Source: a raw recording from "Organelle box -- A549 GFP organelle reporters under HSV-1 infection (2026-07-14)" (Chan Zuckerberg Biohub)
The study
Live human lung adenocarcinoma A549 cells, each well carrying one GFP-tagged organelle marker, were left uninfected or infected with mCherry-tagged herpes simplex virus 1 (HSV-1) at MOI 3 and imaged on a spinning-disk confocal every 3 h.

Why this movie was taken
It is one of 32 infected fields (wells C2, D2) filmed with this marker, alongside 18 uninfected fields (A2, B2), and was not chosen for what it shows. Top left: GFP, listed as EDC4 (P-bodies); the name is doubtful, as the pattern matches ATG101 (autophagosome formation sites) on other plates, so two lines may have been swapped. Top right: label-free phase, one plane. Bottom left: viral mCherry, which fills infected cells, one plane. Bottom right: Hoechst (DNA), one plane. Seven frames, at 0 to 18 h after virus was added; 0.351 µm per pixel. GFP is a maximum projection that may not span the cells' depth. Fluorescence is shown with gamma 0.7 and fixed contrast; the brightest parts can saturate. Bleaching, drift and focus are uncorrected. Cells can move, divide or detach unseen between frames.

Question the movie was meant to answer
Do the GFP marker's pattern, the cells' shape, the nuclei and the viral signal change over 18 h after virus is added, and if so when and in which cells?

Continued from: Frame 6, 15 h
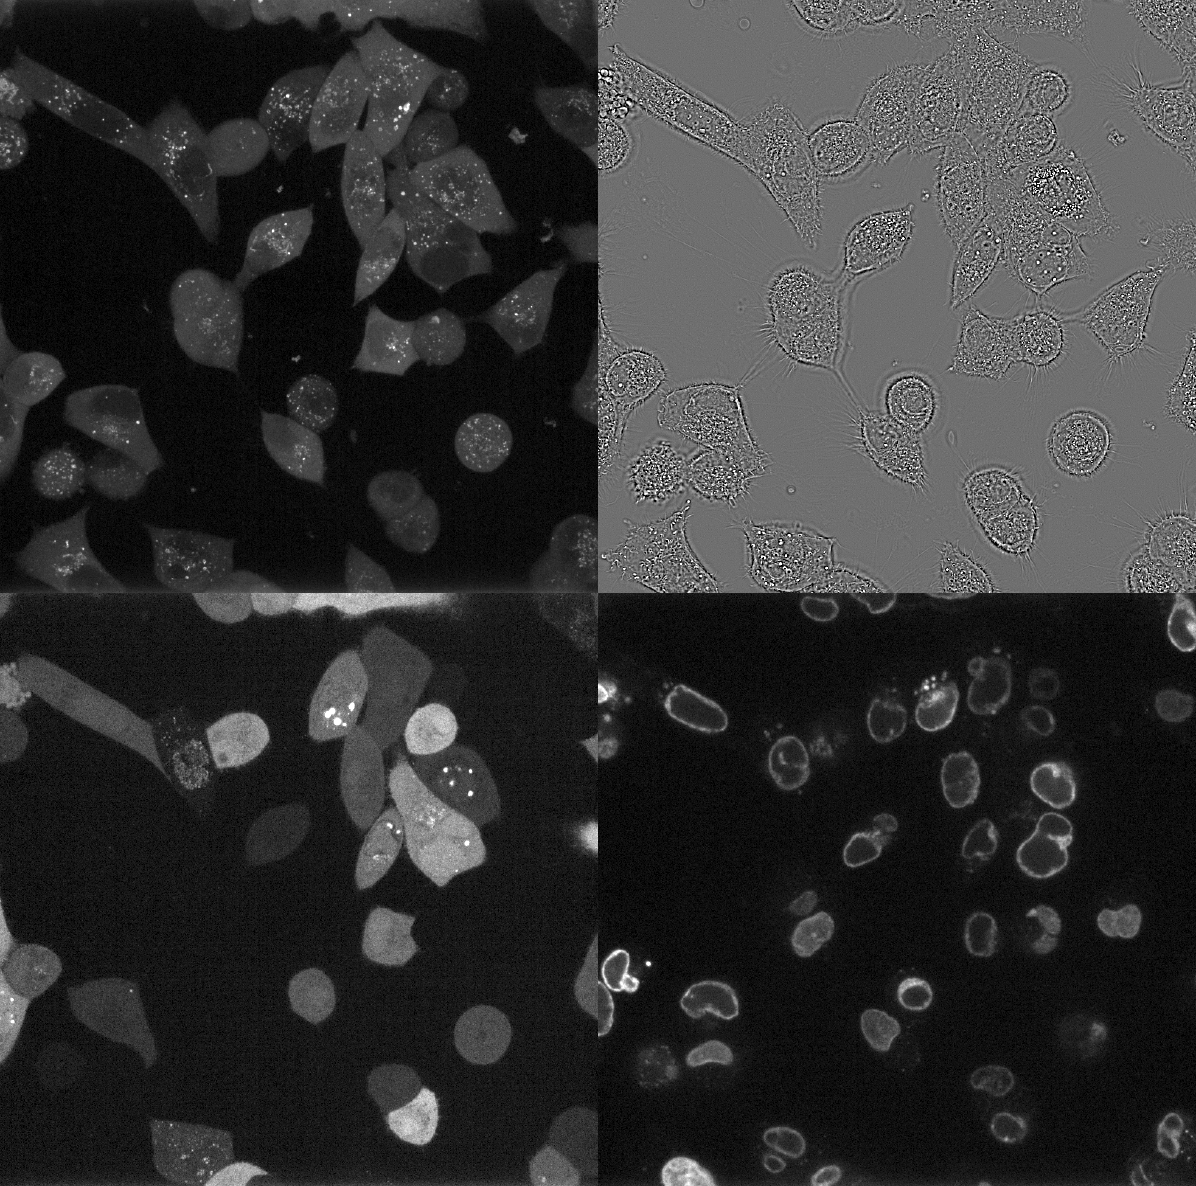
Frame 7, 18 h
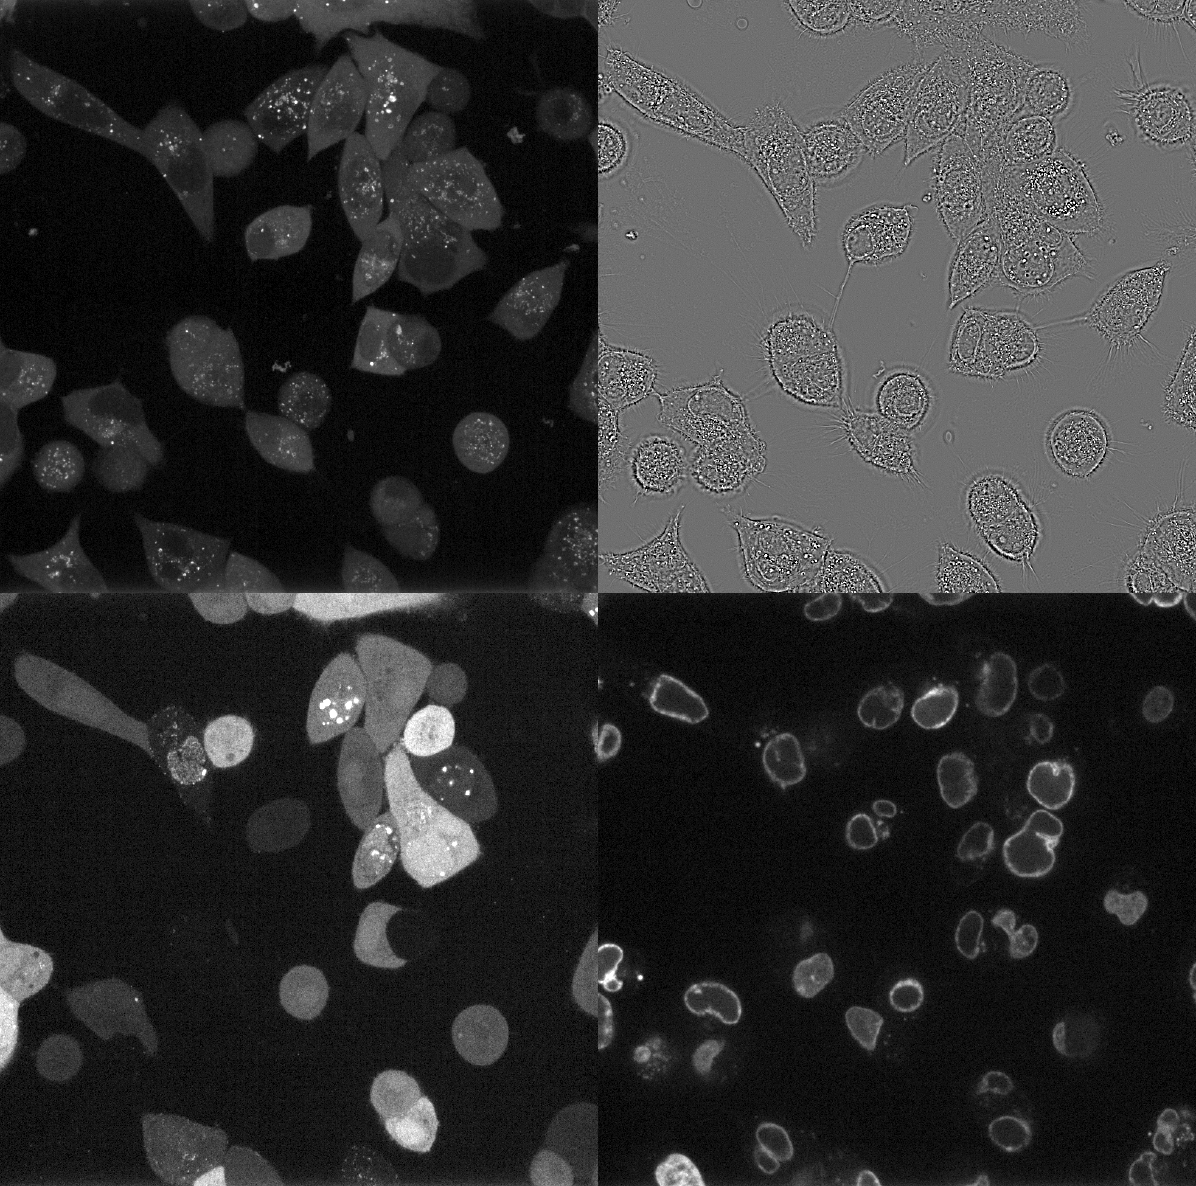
Late infection is still intensifying and still asynchronous. Between 15 and 18 h mCherry rises sharply in the left-edge cell and the dimmer partner of the lower pair, and appears more clearly in a small round cell beside the upper cluster and a rounded cell at lower left. Continuing expression or spread could explain these. Spots also enlarge in an upper-cluster cell.

In the cell touching the long one, mCherry grains still fill the rimmed nucleus while diffuse signal stays low. The reporter elsewhere spreads through the whole cell, so this cell handles it differently; nuclear aggregation of viral protein is one possible cause.

The positive cell below the cluster curves further around its neighbour, whose boundary remains sharp, so they probably overlap or partly envelop without fusing. That neighbour now carries a faint, even mCherry signal of its own while its nucleus stays lobed and textured, suggesting delayed infection. The central pair rounds, and its upper partner also edges just above background; the elongated cell below stays negative. The blebbed left-edge cell is gone, probably detached.

GFP puncta persist in most cells, positive or not, so marker loss is not a uniform consequence of infection. Cells now cover only about 35% of the field, whereas uninfected fields have filled in by this time, which ties the retraction to virus exposure.

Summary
HSV-1 delivers its DNA to the nucleus, where viral genes are expressed and new genomes made while the cytoskeleton and host expression are altered. At 0 and 3 h the A549 sheet stayed nearly confluent, without detectable mCherry. By 6 h most cells had retracted and separated, and one top-edge cell was clearly, though faintly, mCherry-positive. Cover fell from 84% of the field at 0 h to 55% at 6 h and 35% at 18 h, whereas cells in three uninfected fields spread. By 9 h, many nuclei had lost their even chromatin texture and kept a Hoechst rim around a dim interior, consistent with replication compartments displacing host chromatin. mCherry was bright in a few cells and faint in others. From 12 to 18 h it spread and intensified unevenly, with bright spots in some cells, while a few cells stayed negative with textured nuclei. Unequal viral dose, late entry or secondary spread could explain this asynchrony. The GFP-marked structures, juxtanuclear puncta at first, clustered and then scattered in some cells but persisted in most. One blebbed cell present at 15 h was gone at 18 h.

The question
Yes for shape, nuclei and viral signal; only partly for GFP. Cell shape changes first, mainly between 3 and 6 h, in nearly all cells, including a few still mCherry-negative at 18 h. Chromatin begins to shift outward by 6 h, with one clear rim at the field edge; rims are common by 9 h and general in clearly mCherry-positive cells by 15 h. No measured nucleus in the uninfected fields was rimmed. The viral signal is first faint at 6 h, clear at 9 h and widespread by 12–18 h. The GFP pattern changes least consistently: puncta cluster in some cells at 9 h, disperse in several at 12 h and are mostly lost from one at 15 h. Fewer bright puncta are resolved as cells contract, but their density per covered area is similar at 0 and 18 h. Retraction, nuclear rims and mCherry therefore go with virus exposure. GFP changes cannot be separated from rounding, and the marker's identity is unresolved.

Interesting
1. Retraction and reporter expression are uncoupled. The top-edge cell, positive earliest, stays broadly spread in the part in view to 18 h, while the central pair and the elongated cell contract without mCherry, one of the pair becoming barely positive only at 18 h. Uninfected cells do not retract, so handling shared by all wells is not enough. Infection ahead of the reporter, abortive infection, signals from neighbours or something else in the inoculum remain. I am confident of the mismatch, not its cause; UV-inactivated virus and ICP4 staining would test it.

2. Nuclear remodelling and mCherry level are also uncoupled. The long upper-left cell has a rimmed nucleus at 9 h while barely positive, and its neighbour has one at 12 h with only faint mCherry grains, which later fill the nucleus. Replication may begin before much reporter accumulates, or reporter output and location may differ between cells. I am moderately confident; ICP8 staining or EdU labelling of viral DNA, with mCherry tracked more often, would test it.

3. A strongly positive cell curves around a neighbour that becomes only faintly positive at 18 h and keeps textured chromatin. It may be engulfing it, or simply overlapping it, and the neighbour may be infected late or restrict the virus. Envelopment is a low-confidence reading from one plane; z-stacks with a membrane dye and longer imaging would resolve it.

